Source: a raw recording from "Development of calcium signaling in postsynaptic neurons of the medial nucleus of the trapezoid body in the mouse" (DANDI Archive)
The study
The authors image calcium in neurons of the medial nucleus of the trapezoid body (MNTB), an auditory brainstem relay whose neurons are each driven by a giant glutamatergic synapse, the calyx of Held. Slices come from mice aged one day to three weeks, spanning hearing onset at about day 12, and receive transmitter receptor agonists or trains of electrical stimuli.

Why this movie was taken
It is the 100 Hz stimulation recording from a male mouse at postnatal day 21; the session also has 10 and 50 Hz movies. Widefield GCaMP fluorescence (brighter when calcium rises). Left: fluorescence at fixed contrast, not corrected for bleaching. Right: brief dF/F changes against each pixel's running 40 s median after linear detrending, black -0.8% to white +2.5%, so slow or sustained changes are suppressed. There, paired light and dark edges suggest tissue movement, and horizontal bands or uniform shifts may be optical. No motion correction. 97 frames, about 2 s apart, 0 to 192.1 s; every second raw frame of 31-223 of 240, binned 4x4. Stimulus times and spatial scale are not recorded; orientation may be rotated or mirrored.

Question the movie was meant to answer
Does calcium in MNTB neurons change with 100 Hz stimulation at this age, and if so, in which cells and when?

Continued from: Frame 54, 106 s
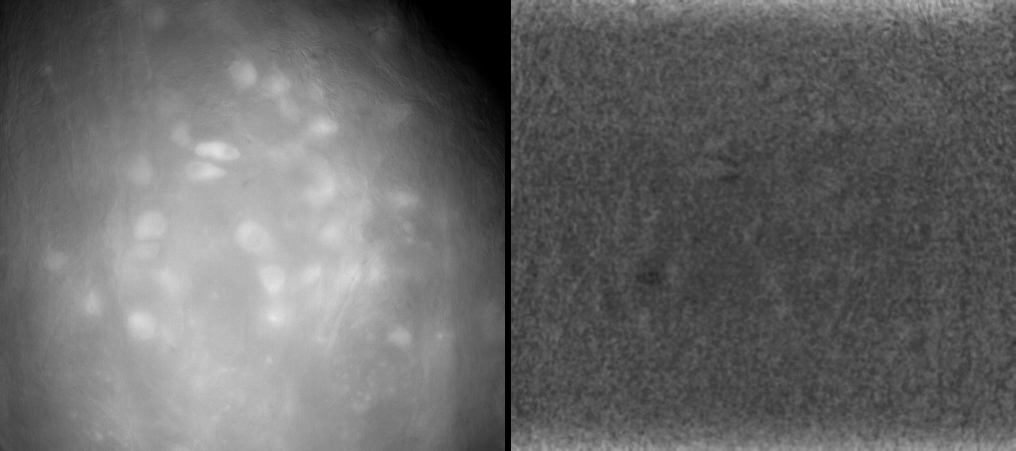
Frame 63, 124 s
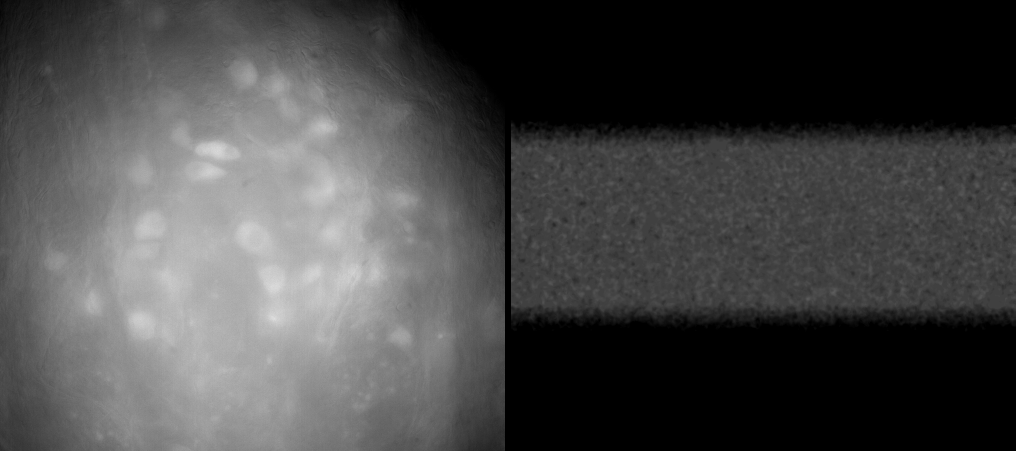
The principal neurons still show no calcium response to 100 Hz input between 106 and 124 s: no cell body rises and decays. Their slow fading continues instead, and most outlined somata have now lost about a quarter of their brightness above the haze since 0 s. Its smooth course across many cells suggests bleaching or slow defocus, with no brief calcium event.

The dark patch on the failing lower-left neuron weakens at 108 s, is a trace at 112 s and is gone by 116 s, but the neuron has not recovered. Its brightness above the surroundings goes on falling to less than a tenth of the original; the patch disappears only because the running median has adapted to the lower level. This favours a lasting loss of indicator over returning calcium or refocusing.

The slice shifts again around 116 s, when the marginal fibres show strong relief that fades by 120 s. The outer tissue starts dropping at its edges at 120 s and is masked by 124 s, across cells and neuropil together, so probably optically. At 124 s silence can be claimed only for the central cells.

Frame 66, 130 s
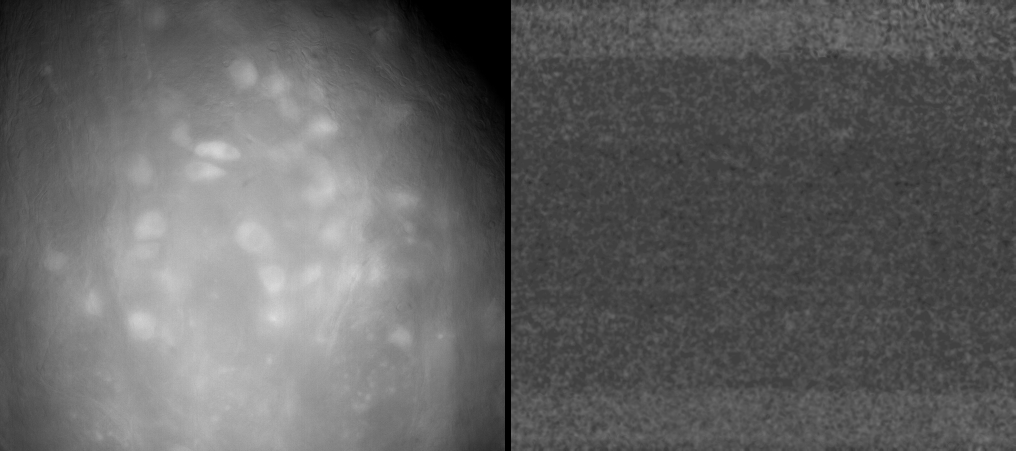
The principal neurons remain at rest from 124 to 130 s, and the slice is unusually still. With the outer tissue readable again by 126 s, the uppermost and lowest somata can be judged, and neither group fills as a whole. The brightest pair shows neither a rise nor paired edges, so this quiet is easier to trust than the earlier stretches disturbed by movement. A large calcium load from 100 Hz input would be visible here, although a response of a fraction of a percent, or one cleared between frames, could still be missed.

The failing lower-left neuron has no dF/F contrast because it is now almost lost in the haze, at about 6% of its earlier brightness above it. A very faint light patch near a soma on the side toward the fibre-rich margin at 130 s barely exceeds the noise, and the nearby fibres have fine relief, so slight movement could explain it. The outer lift, seen from 126 s and wider by 130 s, crosses cells and neuropil together and is probably optical.

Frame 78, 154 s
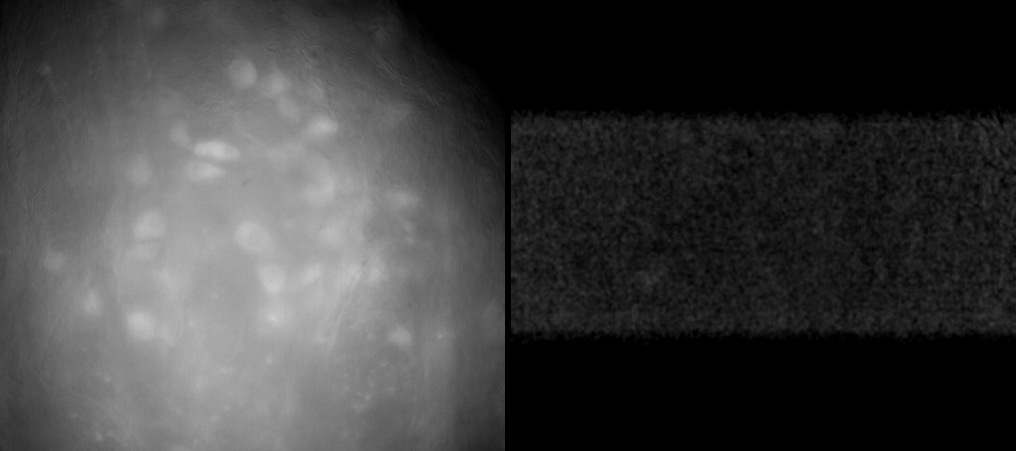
The principal neurons still show no convincing response to 100 Hz input between 130 and 154 s: no soma fills and decays, while the brightest pair and most other somata go on fading slowly and smoothly. The stillness I noted at 130 s ends by 134 s, when the marginal fibres take on strong relief and thin dark streaks cross the central tissue. Edges linger at the brightest pair at 138 s and are nearly gone by 142 s, so the slice shifted and settled within several seconds.

By 154 s a faint, compact light patch marks the place of the neuron that faded in the lower-left group. Its fluorescence has not risen: what remains above the haze has slipped to about 4% of the original. The patch looks light because it is declining more slowly than the trend removed, so no calcium rise in a deep neuron is needed.

The dimming at 134 and 138 s and the outer loss at 154 s span cells and neuropil, so they are probably optical; the latter hides the uppermost and lowest somata.

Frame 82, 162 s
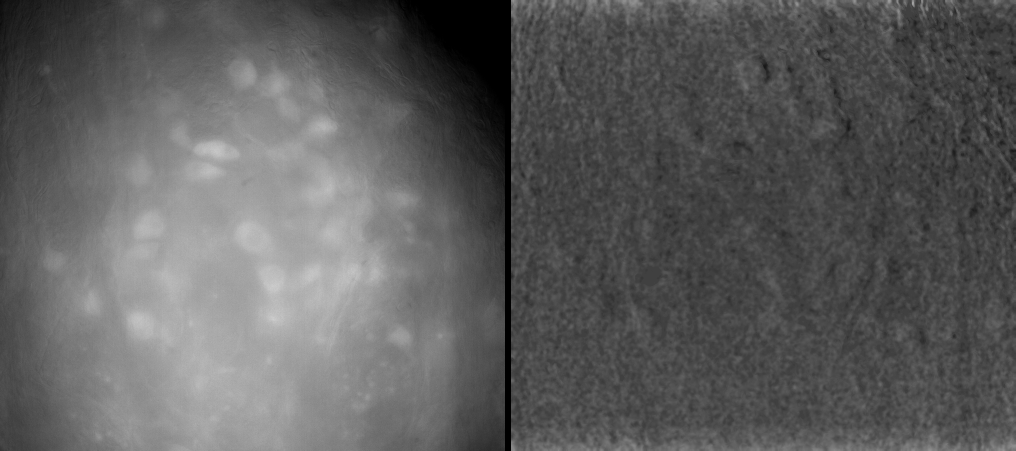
The principal neurons still show no 100 Hz calcium response between 154 and 162 s; instead, the slice drifts. Light edges build by 160 s on the same flank of a central soma and the one below it. By 162 s the uppermost soma is lighter on that flank with a dark crescent opposite, while marginal fibres carry relief. This shared shift, away from the fibre-rich margin, explains the changes better than calcium filling individual cells.

The place of the lost lower-left neuron becomes an evenly grey patch from 156 s, looking light, then matched, then dark as the surrounding tissue rises. Its fluorescence is simply declining steadily there: when a signal changes in one direction it equals its own running median, so dF/F reads exactly zero without noise. The detector is not saturated, and the fading remnant shows no new calcium signal.

The outer dips span cells and neuropil and are probably optical; they hide the uppermost and lowest somata at 160 s.

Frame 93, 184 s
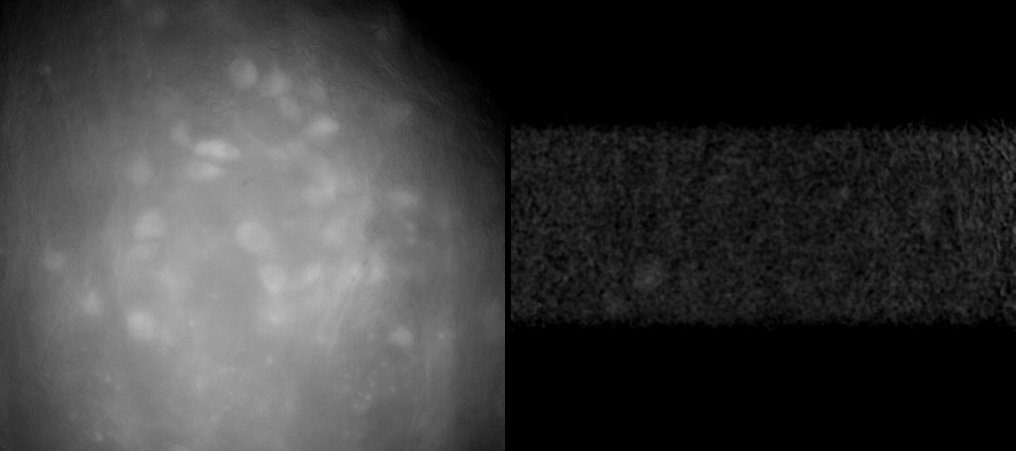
The fibre-rich margin pulls away from the nucleus between 162 and 184 s, so the slice is stretching: the marginal fibres move outward by about 5% of a soma's width while the lower-left neurons hardly move. This accounts for the strong relief on the fibres.

The small bright spot beside the uppermost somata belongs to the same movement. A tiny dark mark sits there until 166 s, begins to clear at 168 s, with a dark edge beside the new bright spot, and is gone by 170 s. The uncovered tissue then keeps its brightness. In dF/F the spot fades through 180 s because its running median catches up, so there is no calcium entry into a fine process and no clearance. A particle or tissue fold shifted out of the way is the simpler reading.

No principal soma fills, so there is still no 100 Hz response in these neurons. The site of the lost lower-left neuron looks dark at 166 s and light at 184 s against tissue that is itself changing; only about 2% of its earlier brightness above the haze remains. The falls at 180 and 184 s cross cells and neuropil and are probably optical; at 184 s they hide the uppermost and lowest cells.

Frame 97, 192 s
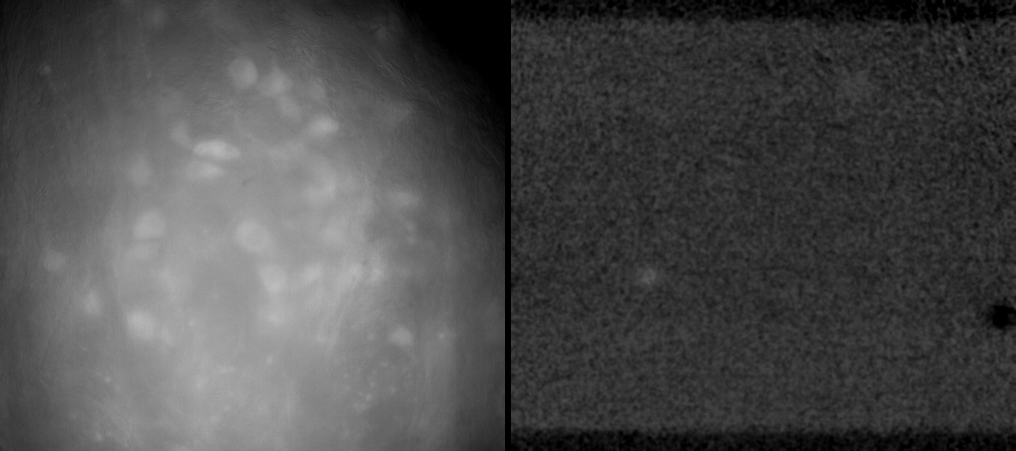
The principal neurons end the recording without a convincing response to 100 Hz input: no clearly outlined soma fills and decays between 184 and 192 s, while the slice shifts slightly, with thin edges on the brightest pair at 188 to 190 s. The outlined somata have typically lost about a third of their brightness above the haze since 0 s.

At the field's edge, beyond the lower somata, a faint blurred body loses fluorescence from 186 s, and by 192 s only about half of its earlier brightness above its surroundings remains. It has no light partner, so sideways movement explains it poorly. It may be another neuron losing GCaMP, like the lower-left cell, although a particle drifting into the light path is also possible.

The light patch in the lower-left group is not a late calcium rise. The neuron there has merged with the haze, at about 1% of its original excess, and the patch looks bright because the local signal fades less than the trend removed.

Near the uppermost somata, fine bright specks at 186 s fade and a broad, faint patch lies nearby by 192 s, over the deep body that dimmed earlier; its fluorescence has not returned either.

Without recorded stimulus times, this cannot separate tight calcium control from ineffective stimulation.

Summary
In the MNTB, each principal neuron receives one calyx of Held and relays its spikes as timed glycinergic inhibition. In work elsewhere, mature neurons have fast AMPA currents and potassium currents that keep spikes brief (PMC9110028), while buffers and pumps clear the calcium that enters. A 100 Hz train tests whether entry outpaces clearance.

No clearly outlined soma brightened and then decayed from 0 to 192 s. Brief deviations of the outlined somata from their surroundings stayed near 0.3% or less of their fluorescence, apart from frames disturbed by optical bands. The main cellular event was a loss: one lower-left neuron held its brightness until 72 s, fell to half by about 84 s and to a quarter by 94 s, and never recovered. A deep, blurred body near the fibre-rich margin followed from about 84 s, and a faint one at the field's edge from 186 s. The other somata faded slowly and smoothly, typically by a third in brightness above the haze.

The slice moved throughout, with its largest swing at 62-82 s and a stretch of the margin at 162-184 s. Many brief field-wide shifts crossed cells and neuropil evenly and were probably optical.

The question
The movie gives no evidence that the outlined principal neurons responded to 100 Hz stimulation. One diffuse change may be linked to the train: the tissue brightened from 92 s, peaked at 94 s and was over by 102 s, strongest away from the fibre-rich margin (about 1.3%, against 0.4% in the centre). In the P7 and P14 100 Hz recordings fluorescence rises at nearly the same point, 92 to 95 s on this clock, so the train probably began near 90 s. The diffuse signal could be calcium in axons, fine processes or blurred cells, but tissue displacement or illumination could also contribute, and part of the gradient persists afterwards.

The cell losses began before the probable train, so they are not a response to it. Small or very brief somatic responses could be missed, and dF/F suppresses slow changes. Without recorded stimulus times, I cannot separate tight calcium control from ineffective stimulation or cut axons.

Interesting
1. One neuron lost nearly all its fluorescence above the haze within about a minute while its neighbours kept their outlines. GCaMP escaping through a failing membrane is my best guess; a local sinking of the cell or a fall from high resting calcium is possible. In the AMPA recording from the same animal, one neuron also vanished within about 20 s, before the tissue-wide rise. Injured, GCaMP-filled neurons that do not respond to stimulation are known from neonatal cortical slices (PMC11232372). Confidence in the loss is high, in its cause moderate to low. Propidium iodide and a calcium-insensitive red marker would test it.

2. The diffuse rise at 92-98 s could be a weak evoked signal outside the outlined somata. Confidence is low to moderate. Repeated trains with logged times, with and without glutamate receptor blockers or tetrodotoxin, would show whether it is evoked and synaptic.

3. The slow fading differs between cells: several on the side toward the fibre-rich margin and beside the lost neuron, and one of the brightest pair, lose about half, others only 15%. Bleaching and focus drift are likely; differing calcium recovery is possible. A red reference marker and z-stacks would separate them.

